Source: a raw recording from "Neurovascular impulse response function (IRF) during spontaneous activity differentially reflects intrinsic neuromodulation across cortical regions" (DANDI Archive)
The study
The authors image the dorsal cortex of awake, head-fixed mice by wide-field microscopy during spontaneous activity, and ask whether the coupling between neuronal activity and blood vessels depends on neuromodulation and arousal, and differs across cortical regions.

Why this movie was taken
It is one of many resting-state runs, not chosen for what it shows, so it may be uneventful. Female Thy1-jRGECO1a mouse, P129; no stimulus. Four simultaneous panels show one field (one of two imaged hemispheres, front up, midline at left), brighter meaning more. Left to right: neuronal calcium (jRGECO1a, -3.9 to +8.6% dF/F); norepinephrine (GRAB-NE, -2.4 to +5.6% dF/F); total hemoglobin change (blood volume, -2.8 to +2.1 uM); deoxyhemoglobin change (-5.9 to +5.2 uM). Single cells are not resolved. In panels 1-2, vessel outlines or dimming as vessels dilate can be artefacts. These are processed, lightly smoothed change-from-baseline movies, masked in black, with no added motion or bleaching correction. Excerpt: frames 1505-1880 of 6000, two averaged per frame, 0.2 s apart, 0 to 37.4 s. Scale not recorded. Pupil, recorded separately: about 0.42-0.44 of eye diameter in the first 3 s, about 0.38 until 16 s, 0.30 at the end (run median 0.31). Whisking was low, with brief small rises.

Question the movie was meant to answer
How do calcium, norepinephrine and the two hemoglobin signals vary over time and across the cortex, and how do they relate to one another as arousal varies?

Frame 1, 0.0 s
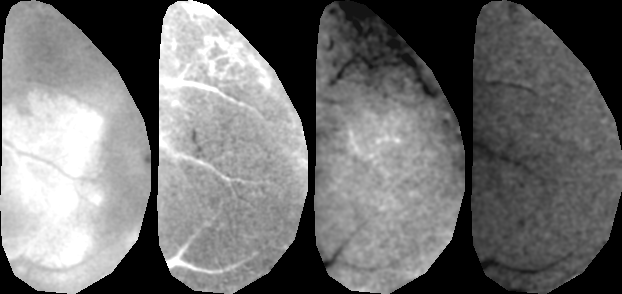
The system is the neurovascular unit of the dorsal cortex. Firing pyramidal neurons admit calcium, which jRGECO1a reports here as pooled population activity. Locus coeruleus axons spread norepinephrine across the sheet, sensed by GRAB-NE. In other work, local activity dilates arterioles through neuronal, astrocytic and endothelial signals, and about a second or more later inflowing oxygenated blood raises total hemoglobin and washes out deoxyhemoglobin. Norepinephrine can oppose this by constricting vessels through adrenergic receptors, while also changing neuronal excitability. The run asks how these influences combine as arousal drifts without a stimulus.

The mouse begins relatively aroused, its pupil well above the run median. Neurons are strongly active across a sharply bordered medial and posterior territory, probably medial somatosensory, parietal, retrosplenial and visual areas, while frontal and lateral cortex is much quieter. Norepinephrine is raised broadly and looks highest frontally, although the bright vessel outlines there are probably hemodynamic artefact. Blood volume is moderately higher in central and posterior cortex and low at the frontal pole. Deoxyhemoglobin is below baseline almost everywhere, lowest medially and along large vessels, probably draining veins, so oxygen supply currently exceeds consumption. One frame cannot tell whether this oxygenation follows the present calcium or earlier activity.

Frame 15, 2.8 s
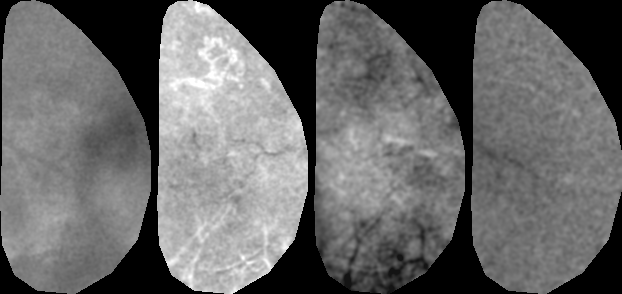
The medial and posterior neurons are ending their bout of activity, and the vessels follow with a delay. Calcium falls over the first 1.4 s, briefly rebounds at 1.6–2.2 s within the same sharp borders, then collapses almost to a uniform low level, with lateral cortex dipping further. That shared territory suggests a network switching on and off together.

As calcium first declines, a branching tree entering from the lateral side, probably middle cerebral artery branches, gains blood, and central volume peaks at about 1.2 s. This fits dilation triggered by the earlier firing. Volume then drops, most in posterior cortex, where vessel outlines turn dark, suggesting constriction. Deoxyhemoglobin stays low in the draining veins until 1.8 s, then rises but remains below baseline, so the oxygen surplus is shrinking rather than gone. Whisking is raised throughout, so faster breathing may have contributed to that surplus: in other mice, breathing rate modulates cortical oxygenation across regions (PMC6893036).

GRAB-NE dims centrally at the volume peak and recovers afterward, probably largely blood absorption. Norepinephrine may therefore have stayed high, consistent with the wide pupil, and could be aiding the constriction.

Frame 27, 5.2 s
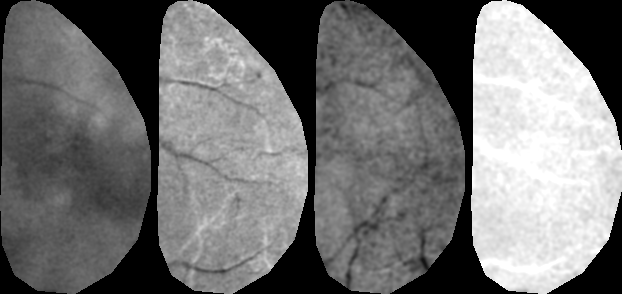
The cortex has swung from oxygen surplus to oxygen deficit. Deoxyhemoglobin climbs slowly until about 4.0 s, then steeply, reaching the top of its range almost everywhere by 5.2 s. The draining veins lead, as expected where they collect blood that has given up its oxygen.

Blood volume falls first: the frontal and central cortex joins the posterior decline and the level is lowest around 4.0–4.8 s, with arterial branches dark, before a slight diffuse recovery. Constriction could have slowed flow so that tissue extracted more oxygen per unit of blood. Neuronal demand does not explain it: calcium shows only brief lateral and patchy bursts, at 3.6 s and 4.8 s, then sinks, most in medial and central cortex. A rise so uniform, steepening after volume has already levelled off, fits a systemic cause at least as well. Whisking has dropped to its resting level since 3 s, so slower breathing is plausible, though breathing was not recorded.

GRAB-NE rises further as volume falls, peaks at about 3.8–4.2 s and stays high to 5.0 s, then drops sharply. Lost blood absorption probably explains that last rise, so norepinephrine was most likely already elevated and sustained, compatible with noradrenergic constriction.

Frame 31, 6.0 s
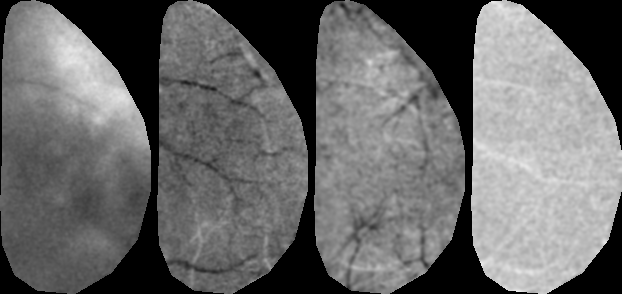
Neuronal activity is shifting to frontal and lateral cortex while the vessels refill. Calcium rises from an anterolateral focus at 5.4–5.6 s, appears in lateral cortex by 5.8 s, and fills the whole frontolateral territory by 6.0 s. Medial and most posterior neurons stay quiet, nearly the reverse of the opening pattern, so these are probably separate networks, perhaps orofacial motor and somatosensory areas here.

Blood volume recovers across the cortex, with small frontal branches brightening near the active focus from 5.8 s. That is early for a response to this burst, so the weaker activity before it may contribute. Deoxyhemoglobin falls quickly everywhere, with veins lagging, as fresh blood washes through. Because quiet medial cortex reoxygenates too, a global release of constriction or a systemic change fits better than local demand.

GRAB-NE keeps dimming, from about 2.3 to 0.5%, although deoxyhemoglobin now falls. Returning blood absorbs some light but probably accounts for only about a third of this, so norepinephrine is probably declining, which would favor dilation.

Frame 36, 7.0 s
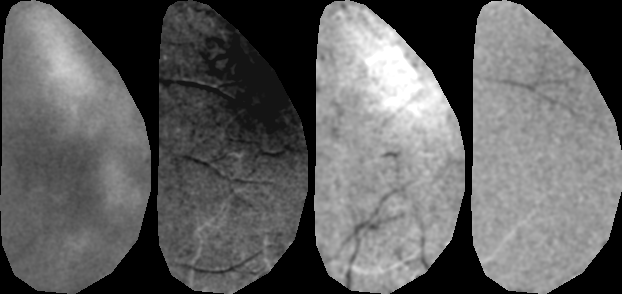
The frontolateral cortex is now showing functional hyperemia: blood is arriving where neurons fired about a second earlier. Calcium stays high there until 6.6 s, then shrinks to a frontal focus and weakens by 7.0 s. Blood volume first rises in small branches, probably pial arterioles, which brighten from 6.2 s and are strong at 6.6 s. The surrounding tissue then fills at 6.8–7.0 s, as expected if dilating arterioles feed the capillary bed. The posterior vessels stay dark, so this dilation is local, unlike the preceding global recovery.

Deoxyhemoglobin keeps falling across the cortex, and the frontal draining vein passes from high to low by 6.6 s, darkening further by 7.0 s. Its blood now leaves better oxygenated, so supply probably exceeds demand upstream.

GRAB-NE darkens first along those branches, then bottoms out across the filled territory. This is mostly blood absorption, so norepinephrine is unreadable there; its milder dimming elsewhere still allows some decline.

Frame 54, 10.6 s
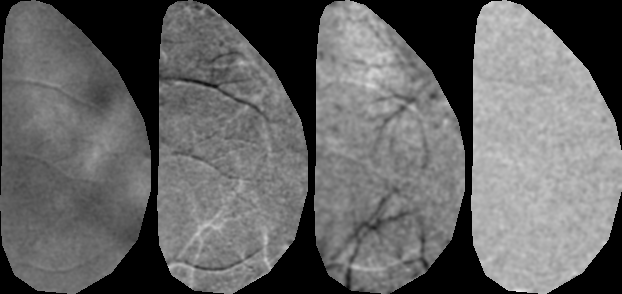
The frontal hyperemia peaks and then ends, and arteries beside it constrict although neurons still fire in patches. Frontal tissue volume tops out at 7.2–7.4 s, about 2 uM above baseline, and falls by 8.2 s, leaving a small branch, probably a pial arteriole, filled until about 9.4 s. The frontal vein gains volume and carries low deoxyhemoglobin at 7.6–8.2 s, as expected when the oxygen-rich surplus drains. Deoxyhemoglobin then drifts up throughout the tissue.

Calcium moves from frontolateral cortex to a strong lateral patch at 8.6 s, then a central focus at 9.4–10.0 s, before weakening. Frontal and anterolateral volume rises again at 9.2–9.4 s, about a second after renewed firing there, a second, smaller hyperemia. The lateral patch gets none that is clear: lateral arterial branches lose blood from about 8.2 s, ease briefly near 9.4 s and narrow again, while the posterior ones stay constricted. Coupling looks weaker there, perhaps because the burst is briefer.

GRAB-NE recovers as frontal blood leaves, but the recovery is no larger than reduced absorption would give. With whisking low and the pupil steady near 0.38, nothing here shows a norepinephrine rise, so noradrenergic constriction is not needed to explain the narrowing.

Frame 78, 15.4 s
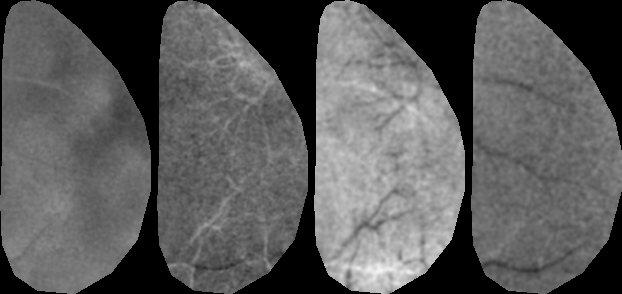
Local hyperemia in frontal cortex is giving way to a posterior hyperemia and a brain-wide reoxygenation. Deoxyhemoglobin first peaks mildly at about 11.0 s and stays slightly raised. Lateral neurons fire strongly at 11.2–11.8 s, with a weaker frontal burst, and both have subsided by 12.2 s. The frontal arterioles dilate by 13.0 s and their tissue stays filled at 13.8 s, a plausible delayed response. The stronger lateral burst draws only a modest volume rise, so calcium amplitude alone does not set the vascular response.

Medial and posterior neurons then fire at 14.0 s, and central and posterior ones again at 14.8 s. Posterior tissue gains more than 1 uM of blood from 14.4 to 15.0 s, about a second after the first burst, as local hyperemia would, although the posterior arteries remain narrow. Deoxyhemoglobin began drifting down before 14.0 s and plunges almost equally everywhere from 14.4 s, including in quiet frontolateral cortex, so local demand cannot account for it. Whisking rises in the same period; faster breathing, which in other work accompanies whisking (PMC4887653) and modulates oxygenation across cortical regions (PMC6893036), is a plausible cause. The veins now carry well-oxygenated blood.

GRAB-NE changes little beyond what blood absorption predicts, with local dimming over the filled frontal cortex, so there is no sign that norepinephrine fell to release the vessels.

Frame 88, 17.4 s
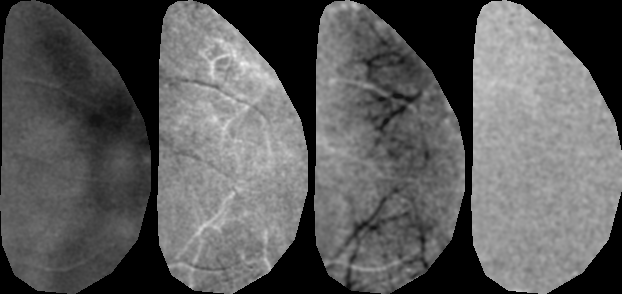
The cortex loses its oxygen surplus again as arteries constrict, despite a strong neuronal burst. Medial and central neurons fire together at 15.8–16.0 s within a sharp lateral border, then fall quiet by 16.4 s; anterolateral calcium sinks lowest by 17.0–17.4 s.

Blood volume is already falling by 15.8 s, so that drop is not a delayed response to this burst. It partly recovers at 16.4–16.8 s, then falls sharply at 17.4 s, when frontolateral arteries join the posterior ones in strong constriction. Medial tissue keeps more blood than silent frontolateral cortex, so the burst may have left a modest hyperemia that offsets a wider constriction. Deoxyhemoglobin climbs to 16.4 s, when the draining veins lose their oxygen-rich signature, dips during the partial refilling and rises again by 17.4 s.

GRAB-NE moves opposite to volume, rising by 16.0 s, dipping at 16.8 s and rising again. Lost blood probably accounts for less than half of the first rise, so a real pulse of norepinephrine is plausible, near the end of the whisking that began around 13.5 s. It would fit noradrenergic constriction, although volume falls no later than the sensor rises, so the order does not prove it.

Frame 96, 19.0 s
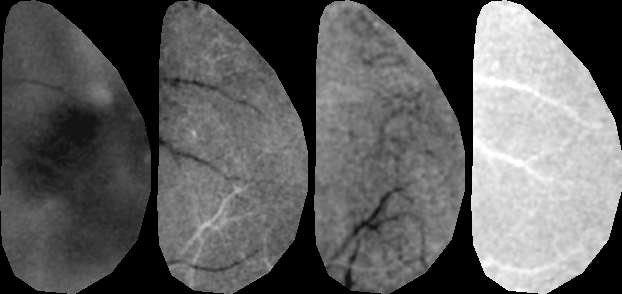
The cortex repeats the sequence seen near 5 s: constriction, then oxygen deficit, then refilling. Frontolateral arteries stay narrowed through 17.6 s and ease unevenly from 18.0 s, with their tissue largely refilled by 18.8 s, while the main posterior artery remains constricted. Deoxyhemoglobin climbs steeply from 17.6 s and peaks everywhere at about 18.6 s, veins foremost. Volume fell first again, so slowed flow and greater extraction may contribute. But volume loss is regional and the deoxygenation almost uniform, and whisking has just subsided, so slower breathing or another systemic cause fits at least as well.

Neurons alternate quickly between firing and silence. An anterolateral focus fires at 18.0 s, then a narrow lateral strip, probably somatosensory, at 18.2 s, suggesting rapid spread or sequential recruitment. Flanking and central cortex falls deeply silent at 18.4 s, lateral and posterolateral neurons fire at 18.6 s, and central cortex is deeply silent again by 19.0 s, as inhibition or network off-states would produce. These bursts are too brief and local to explain the uniform deoxygenation, and refilling starts too early to be mainly their response.

GRAB-NE holds until about 18.2 s, then dims by 19.0 s. Most of this follows the loss and return of blood, so it gives little evidence about norepinephrine.

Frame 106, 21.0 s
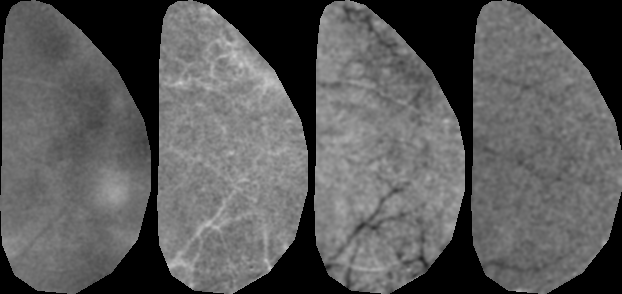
The cortex swings from deficit back to an oxygen surplus, but its arteries are already constricting again frontally. Deoxyhemoglobin falls from near the top of its range to well below baseline, about -1.7 uM, with veins changing from deoxygenated to oxygen-rich by 20.4 s. Blood volume rises over the first second, and frontal veins gain blood, consistent with renewed flow reaching the drainage. The washout starts before the calcium burst at 19.8–20.0 s, so that burst cannot have launched it. Whisking rises again from about 19.5 s while the washout continues through quiet and active cortex alike, so faster breathing may be deepening it.

Anterolateral arterial branches narrow at 19.4–20.0 s beside silent neurons, while the posterior artery stays constricted. Overall volume then slips and a frontal network narrows by 21.0 s. Arterial tone is therefore regional even though oxygenation changes almost everywhere.

Neuronal activity passes from a central-medial focus at 19.8–20.0 s to lateral cortex, ending posterolaterally at 21.0 s, probably by sequential recruitment.

GRAB-NE dims during refilling and rebounds as volume falls, brightest along the narrowing frontal branches. Some of the rebound is absorption, but by 21.0 s it begins to exceed what the small volume loss predicts, so norepinephrine may be starting to rise.

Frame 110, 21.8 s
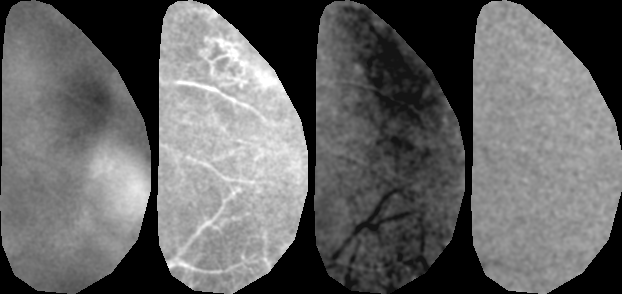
Arteries across the cortex are constricting strongly, and the oxygen surplus has ended, opening the sequence seen near 5 and 17 s for a third time. Frontolateral branches darken first, then their surrounding tissue empties rapidly at 21.6–21.8 s, while the posterior artery constricts further. Medial tissue keeps more blood. The draining veins still hold volume and oxygen-rich blood at 21.2–21.4 s, then lose both signatures, as expected when supply is cut upstream. Deoxyhemoglobin rises to baseline nearly uniformly, although the volume loss is regional.

Lateral neurons fade by 21.4 s, then fire strongly in a broad patch at 21.8 s beside a silenced anterolateral focus. The constriction began before this burst, so the burst cannot be its cause; silence there may remove local dilating drive, but the emptied territory extends beyond it.

GRAB-NE rises broadly, by nearly 3% since 20.8 s. Reduced absorption over emptied tissue probably explains about half; medial cortex, which keeps more blood, brightens almost as much as frontal cortex, so a widespread rise in norepinephrine is likely to be part of it. It follows the whisking bout of 19.5–21 s, and would fit noradrenergic constriction. Bright veins that still hold blood show that some imperfect correction remains.

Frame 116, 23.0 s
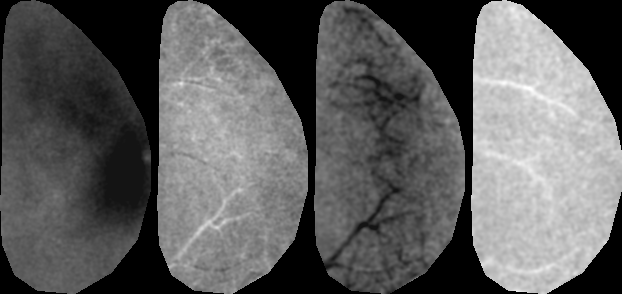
The cortex enters its third oxygen deficit while frontolateral tissue begins to refill. Deoxyhemoglobin climbs almost uniformly to a high level by 22.8–23.0 s, with draining veins leading from 22.2 s. As before, volume fell first, so blood slowed by the constriction may have given up more oxygen; the uniform climb and the end of whisking around 21 s also allow slower breathing. Overall volume stays near its low throughout. The emptied frontolateral tissue regains some blood from 22.0 s, but its arterial branches and the posterior artery remain narrowed at 23.0 s, so capillaries and veins probably take up much of the gain.

The lateral neurons stop firing by 22.2 s, then the same territory falls deeply silent by 23.0 s, probably through inhibition or a network off-state. Frontal and anterolateral neurons fire briefly at 22.6–22.8 s. Neither this nor the lateral burst yet draws clear local hyperemia.

GRAB-NE peaks at 22.0 s and halves by 23.0 s. Because blood volume barely changes meanwhile, added blood cannot explain this fall, so norepinephrine is probably waning. Rising deoxyhemoglobin may contribute, since the veins change from bright to dark as they deoxygenate.

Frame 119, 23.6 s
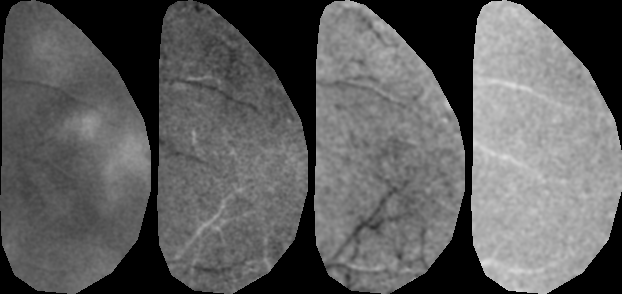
The cortex passes the peak of its third oxygen deficit as frontolateral arteries relax and their tissue refills. The narrowed branches largely regain blood by 23.2 s, part of a step seen across the cortex, and frontal volume keeps rising to 23.6 s. The posterior artery eases only partly, again showing regional tone. Deoxyhemoglobin peaks around 23.2 s, then falls throughout the tissue while the veins still carry deoxygenated blood, as expected when fresh blood reaches the tissue before the drainage.

The silent lateral neurons recover by 23.4 s and fire by 23.6 s, alongside a neighbouring central-anterolateral focus. This quick rebound favors a network off-to-on transition. Refilling precedes that firing, so it cannot be its cause, although the frontal burst at 22.6–22.8 s may contribute locally.

GRAB-NE dims broadly, most frontally where volume rises most. Falling deoxyhemoglobin cannot explain this. Added blood probably accounts for about two thirds, and continued waning of norepinephrine, which would favor relaxation, could supply the rest.

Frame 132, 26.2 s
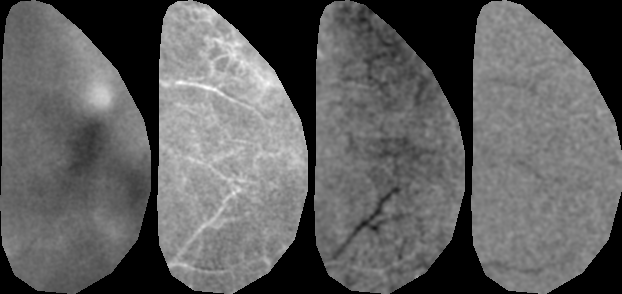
The cortex emerges from its third oxygen deficit into a surplus, but its arteries constrict again in two successive territories. Deoxyhemoglobin falls to near baseline by 24.0 s, rises modestly to 24.8 s, then drops to about 1.3 uM below baseline by 25.8 s, almost equally everywhere. Whisking is raised from about 22.5 to 25.5 s, so faster breathing may have driven this oxygenation. Anterolateral branches narrow from 24.0 s and are tightest at 24.4–24.8 s; they relax by 25.4 s, before frontal tissue and its small vessels lose blood by 26.2 s. The posterior side branches ease while their parent artery stays narrowed, so tone differs even along one arterial tree.

Neurons fire in a lateral patch, then strongly posterolaterally at 24.2 s and at the lateral edge again at 24.4 s. Lateral volume is raised at 25.4 s, possibly a delayed hyperemia, although the anterolateral rebound overlaps it. By 26.2 s an anterolateral focus fires strongly beside deeply silent cortex, suggesting local inhibition or a network off-state. The frontal constriction was already developing.

GRAB-NE brightens first over the narrowed anterolateral branches, largely from reduced absorption, then broadly at 26.2 s, by somewhat more than the volume loss predicts. A norepinephrine rise following the whisking is therefore possible, though one step this size is not proof.

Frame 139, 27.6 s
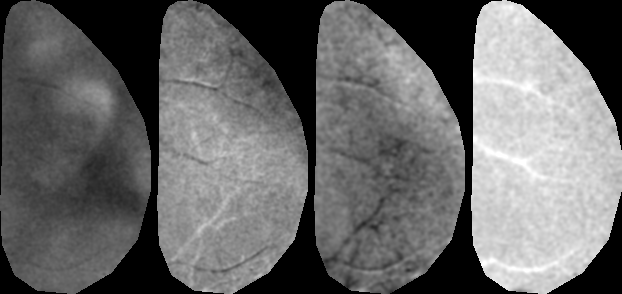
The cortex enters its fourth oxygen deficit, roughly 4–5 s after the third, so the cycle is now recurring quickly. Arteries constrict more widely first: frontal vessels and a central-lateral cluster narrow through 26.8 s, and the posterior artery stays tight. Deoxyhemoglobin then climbs steeply and almost uniformly by 27.2–27.6 s, with the draining veins foremost while they lose volume. This again fits slowed flow and greater extraction, but whisking has ceased since 25.5 s, so slower breathing is an equally good explanation for so uniform a change.

Anterolateral neurons peak at 26.6 s, then fade as lateral cortex falls silent, most deeply at 27.2 s. Frontolateral tissue refills from 27.2 s, while central-lateral branches remain narrowed. This location and the delay of about 0.6–1 s suggest local hyperemia from that burst, although general arterial relaxation may contribute. Frontal and anterolateral firing resumes by 27.6 s, too late to start the refilling.

GRAB-NE peaks with the constriction at 26.8 s, then falls, most where blood returns. Blood volume probably accounts for about half of the rise and half of the fall; the rest is widespread and is compatible with a brief norepinephrine pulse 1–2 s after the whisking ended. Darkening veins again show some oxygenation artefact.

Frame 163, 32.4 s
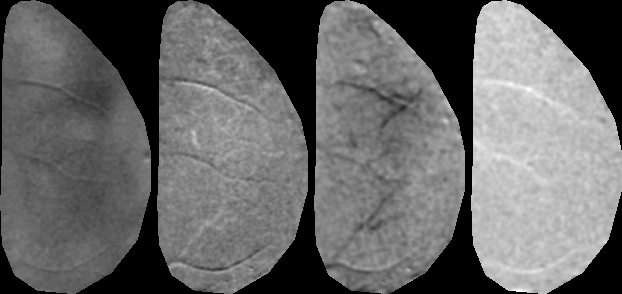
The cortex reoxygenates from its fourth deficit and, after a pause near baseline, drifts into a milder fifth one. Deoxyhemoglobin falls fast until 29.2 s, shows a small bump near 30.8 s, then climbs everywhere by 32.4 s, with draining veins foremost.

Anterolateral neurons still fire at 28.0–28.4 s, and frontolateral tissue holds the most blood, supporting local hyperemia. By 29.2 s those neurons are silent and their arterial branches narrowed. Silence deepens across lateral cortex at 30.0 s and persists centrally at 31.6 s; lateral volume is reduced at 30.0–30.8 s, and the anterolateral branches narrow again at 32.4 s. Withdrawal of local dilating drive could therefore contribute to regional constriction. The posterior artery stays tight, easing only late, and the posterolateral burst at 29.2–30.0 s draws no clear hyperemia, so coupling differs by region.

The silence breaks abruptly: at 32.0 s central and lateral neurons fire together in a strong band across the cortex, while anterolateral neurons do not join equally, and the burst is over by 32.4 s. As lateral volume begins to rise at that point, an early local response is possible. Deoxyhemoglobin was already climbing, so the burst did not start the deficit.

GRAB-NE rises to about 30.6 s as volume falls, dims near 31.6 s, then partly recovers. Mostly this mirrors blood absorption, so norepinephrine remains unresolved.

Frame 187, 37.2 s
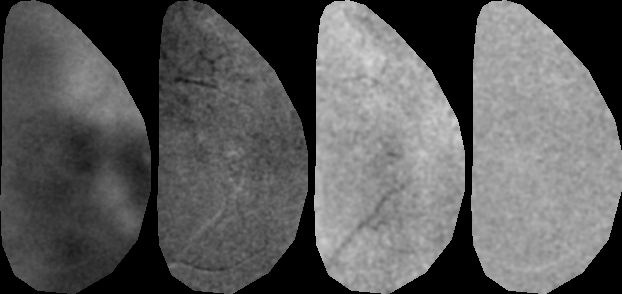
The cortex leaves its fifth oxygen deficit and refills, and the deoxygenation cycles become small. Deoxyhemoglobin drops to baseline by 33.2 s, then wavers up to only about 1 uM above it, near 34.8 and 37.0 s. Blood volume climbs in steps to a high level in frontal and lateral tissue by 37.2 s. Extra blood without a renewed oxygen surplus suggests that supply and consumption are nearly matched.

Lateral neurons fire strongly at 33.2 s and again at 34.4 s, and lateral tissue meanwhile holds more blood than the rest of the cortex, a modest hyperemia that probably also reflects the preceding band of activity. A broad silence follows at 34.8–35.4 s. Central, lateral and frontal neurons then fire together at 36.0 s, and frontolateral tissue fills about a second later, as local coupling would give.

Tone remains regional: the posterior artery stays narrowed, though less so. Anterolateral neurons are silent for most of 33.4–35.8 s, and their arterial branches are tightest at 36.2–36.4 s, about a second after the deepest silence. They relax as anterolateral firing resumes at 36.8–37.2 s, supporting withdrawal of local dilating drive.

GRAB-NE falls overall, lowest frontally where blood accumulates. Absorption probably explains about half, yet the pupil has narrowed to 0.30, so waning arousal and norepinephrine probably help release arterial constriction.

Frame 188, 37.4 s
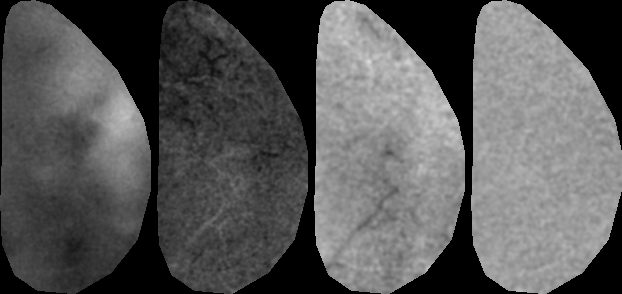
Lateral neurons switch from deep silence to strong firing within 0.2 s, joining the frontolateral population that was already active. Central and posterior foci stay quiet, so the change is regional. As at 23.6 s, such a quick rebound fits a network off-to-on transition, with released inhibition and recurrent excitation probably recruiting the neurons together.

The vessels barely respond: lateral and frontal tissue was already well filled, the posterior artery remains narrowed and deoxyhemoglobin stays near baseline. The existing volume therefore reflects earlier activity or general arterial relaxation, and any hyperemia from this burst would come after the excerpt ends.

GRAB-NE drops broadly by about 0.8%, most frontally, although blood volume hardly changes. The sensor signal has jumped this much between neighbouring moments many times in this recording, so the single step says little about transmitter. Its low level over the last two seconds is the better evidence, and fits low norepinephrine with the narrow pupil.

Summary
Active neurons can dilate nearby arterioles, bringing blood that washes out deoxyhemoglobin; norepinephrine can oppose this. The mouse began relatively aroused. Medial and posterior neurons fired together within sharp borders, while the cortex held an oxygen surplus (0.0–1.8 s). Arteries then constricted and deoxyhemoglobin rose almost everywhere by 5.2 s. A frontolateral burst at 6.0–6.6 s was followed by filling of small arterioles, then of their tissue, by 7.0 s: the clearest local hyperemia.

Afterward, neuronal bursts moved between frontal, lateral, central and posterior territories; posterior tissue filled about a second after a burst at 14.0 s. Widespread deoxygenation returned near 18.6, 23.2, 27.4 and, more mildly, 32.4 s. Volume generally fell about 0.6 s earlier, so slowed flow may have raised oxygen extraction, but the near-uniform spread and its link to whisking point to a systemic contribution. The posterior artery stayed narrowed from about 2.8 s, easing slowly, even as frontal vessels relaxed. By 37.4 s frontolateral neurons were active, frontal and lateral tissue was well filled, deoxyhemoglobin was near baseline, GRAB-NE was low and the pupil had narrowed.

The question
The movie answers partly. Calcium varied regionally within fractions of a second; blood volume combined local responses with wider swings (about two thirds of its variance was shared by the whole cortex); deoxyhemoglobin was almost entirely shared (about 96%). Once the shared swing is set aside, volume follows calcium by about 0.6–1.2 s in most regions and about 2 s medially, most tightly in frontal cortex (r about 0.8), less in lateral (about 0.6) and least in central cortex (0.3–0.4). Constriction shared across the cortex can hide this, as during the lateral burst at 21.8 s.

GRAB-NE moved opposite to blood volume. Regional differences in blood dim it by roughly 1.1% per uM, which accounts for the frontal dimming at 7.0 s but only about half of the broad pulses near 22.0 and 26.8 s, so real norepinephrine rises are likely there. Because in other work even inert fluorescent protein changes with blood (PMC12119086), this split is an estimate. These pulses came with, not clearly before, the constrictions. GRAB-NE was also high at the start with a wide pupil and low at the end with a narrow one, which fits falling arousal. The movie cannot show that norepinephrine altered coupling.

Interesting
1. Brief whisking bouts organized the slow cycles. More whisking was followed within about 1.5 s by lower deoxyhemoglobin everywhere (r -0.64), then 1.5–3 s later by higher GRAB-NE (0.59) and lower volume (-0.62), with deoxygenation every 4–5 s between 18 and 32 s. The oxygenation link also appears in three other recordings of this study; the norepinephrine link reappears in another run of this mouse but not clearly in two other mice. Whisking is coordinated with rapid breathing (PMC4887653), and breathing rate modulates cortical oxygen (PMC6893036). Confident of the association, unsure of the cause. Test: record respiration and blood pressure, and see whether the cycles lock to them.

2. The posterior artery stayed narrowed while frontal arteries cycled. Tone may be set separately by region, through differing local drive, innervation or receptors. Moderately sure; it was not narrowed at 1.0 s, so a fixed baseline offset is unlikely. Test: measure arterial diameters by two-photon imaging, with local adrenergic block.

3. Neurons fell deeply silent in bounded territories, some rebounding within 0.2–0.6 s (23.0–23.6, 37.2–37.4 s), and nearby arteries sometimes narrowed (29.2–32.4, 35.2–36.4 s). These may be local off-states that withdraw dilating drive. Confident of the silences, tentative on the vascular link. Test: record local field potentials and spikes, then silence the same patch optogenetically while imaging its arteries.

